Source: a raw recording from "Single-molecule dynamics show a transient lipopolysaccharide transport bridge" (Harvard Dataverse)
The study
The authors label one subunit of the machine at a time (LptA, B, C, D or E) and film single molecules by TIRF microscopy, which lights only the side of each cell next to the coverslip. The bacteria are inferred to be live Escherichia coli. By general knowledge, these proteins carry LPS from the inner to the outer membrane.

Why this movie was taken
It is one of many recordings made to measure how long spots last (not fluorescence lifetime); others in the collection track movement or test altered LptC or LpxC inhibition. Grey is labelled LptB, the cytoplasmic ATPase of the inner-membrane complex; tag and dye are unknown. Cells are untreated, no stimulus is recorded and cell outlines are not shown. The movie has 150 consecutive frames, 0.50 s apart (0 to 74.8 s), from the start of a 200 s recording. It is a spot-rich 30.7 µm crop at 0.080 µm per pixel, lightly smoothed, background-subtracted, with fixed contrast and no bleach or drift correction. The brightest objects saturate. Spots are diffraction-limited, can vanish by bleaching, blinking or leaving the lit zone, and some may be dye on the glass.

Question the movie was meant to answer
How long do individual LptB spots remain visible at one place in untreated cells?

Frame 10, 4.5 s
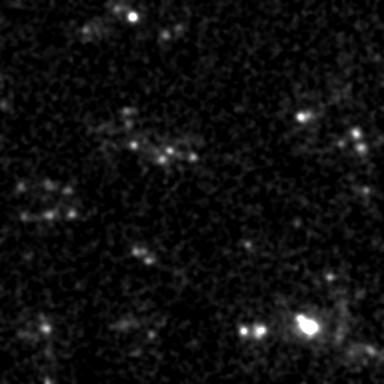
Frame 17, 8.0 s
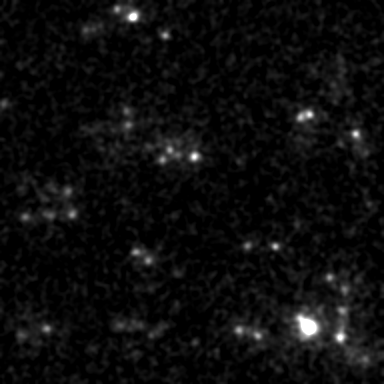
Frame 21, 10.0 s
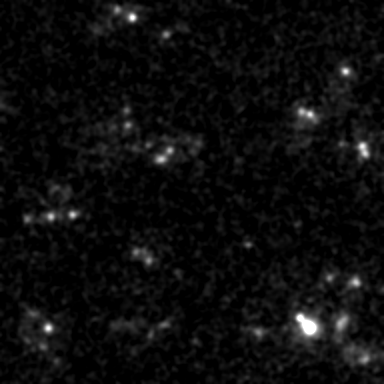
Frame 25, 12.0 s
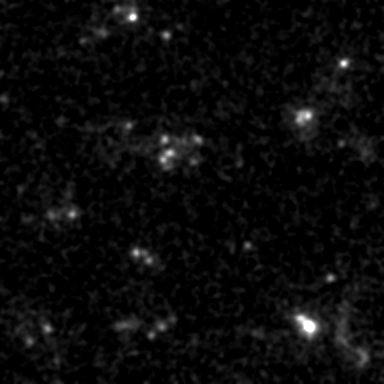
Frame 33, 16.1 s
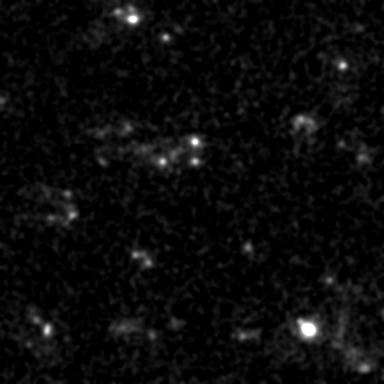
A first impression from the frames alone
The 42 s stay may be a longer, about 59 s occupancy joined by a second complex. Seen: the faint isolated LptB spot that switches on near 3.0 s lies at about the same place, within drift, as the bright spot dated from 20.6 s and lost near 61.8 s. Signal is there in the sampled frames between. It is faint to 17 s, double at 19.1 s, bright and compact at 21-26 s, then back to about a single dimmer spot by 29.6 s. The notes treat the early spot as possible dye on glass and the later one as a separate stay. Inference: one long-held LptB may have been joined for about 8-10 s by another labelled complex that then left or bleached. A reused or shared anchor would give this. A new molecule stopping beside glass-bound dye by chance would be a coincidence at this spot density.

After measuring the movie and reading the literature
Two neighbouring LptB spots, not one long stay
At the one site examined, what looked like a single LptB spot held for about 59 seconds is two spots about a third of a micrometre apart, whose visible times overlapped for about five seconds.

What could not be tested comes first. The source paper was not readable. The search for similar pairs in four other movies was uninformative, because the same detector missed the known pair in this movie. Nothing here tells LptB from dye on glass, or release from bleaching. All claims concern one site.

The question was whether one LptB molecule stayed about 59 s at one place, joined for a while by a second complex, as a shared or reused anchor would give. The signal is real: a dim spot appears at 3.0 s, light persists to about 62 s, and there is a bright interval around 20-25 s. The premise of a single place is wrong. The field slides several pixels during frames 29-49, which in the raw film brings the later spot almost onto the earlier one. After correction they lie 0.34 µm apart. Four reference spots not used in the correction give 0.29-0.41 µm. The references disagree by up to about 1.5 px, so the exact distance is uncertain, but 4 of 4 keep the two apart.

The bright interval confirms this without comparing early and late frames. A free two-spot fit to frames 41-51 returns both lone positions and both lone brightnesses. Eight of eight lone-phase blocks return only a trivial second spot. Both positions are lit in 11 of 11 overlap frames and 1 of 102 lone-phase frames. Single frames are noisier: the two-spot model wins in 8 of 11, and elongation also occurs in 7 of 10 of frames 52-61, where a brief third spot appears nearby. The early spot is gone at frame 52 while the late one continues. The reader's story needed the early molecule to persist and the newcomer to leave.

The simple reading is two visible periods, about 22 s and about 42 s, overlapping by about 5 s. The original 42 s dating stands. Moving spots cross the site just before the second becomes fixed; that one of them stopped is inference. Closeness is unsurprising in this crop: 10 pairs of stays lie 3-10 px apart against 9.1 expected.

The processing matters. The movie is smoothed and uncorrected for drift, and the first reader saw sampled frames; together with diffraction these produced the impression of one long stay. The time-averaging I used does not create the second spot, since lone-phase averages lack it. The nearest paper opened, PMC11898776, tracks LPS transport in E. coli and does not address this in the passages read. No evidence for a shared anchor remains.

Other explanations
(1) One held LptB joined by a second at the same anchor (the reader's idea), under 2%. For: unbroken light and a rise then fall in brightness. Against: the offset, and the spot lost at 25 s is the early one (A), not the newcomer.
(2) One emitter or the cell shifting about 0.34 µm, about 2%. Against: both positions are lit together in 11 of 11 frames at their lone amplitudes.
(3) Drift-correction error, about 1%. For: the correction is imperfect, since independent references differ by up to about 1.5 px and the large nearby object departs by 1.3 px late on. Against: every reference leaves at least 3.6 px, and the overlap fit does not depend on them.
(4) Linked neighbours on one larger structure, about 3% (a reading of the two-emitter result, so included in the 95%). Not excluded, but the main movie has 10 pairs of stays 3-10 px apart against 9.1 expected.

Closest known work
Nearest paper opened: PMC11898776 (passages). Same: E. coli, LPS transport in live cells; it cites the source paper for single-molecule detection of bridges. Different: labelled wheat germ agglutinin, bulk transport; no LptB stays or site reuse in the passages read. What is left as new: nothing biological, only the correction of this one site. PMC10842706 (source; tried, not readable): no comparison possible. PMC3674922 and PMC8336786 (openings only): single-molecule photobleaching to count receptors or oligomer units; related step logic, different systems.

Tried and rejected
Whole-field phase correlation failed on a software argument; fixed spots were fitted instead. My earlier statement that fixed spots elsewhere stay within about 1 px was too strong: in the automatic early-late match only 7 of 16 other matched spots did, and two of those defined the drift. The rest include the saturated edge spot (2.6 px), spots in crowded cells, and matches that may be different molecules, for example (341,69) at 5.1 px. I therefore ran the independent-reference test. Saturation is at most 16 pixels in any of frames 42-56 and absent from the lone phases used for position. Pairs under 3 px apart mostly look like broken links and were not taken as site reuse. LptA movies were not opened.

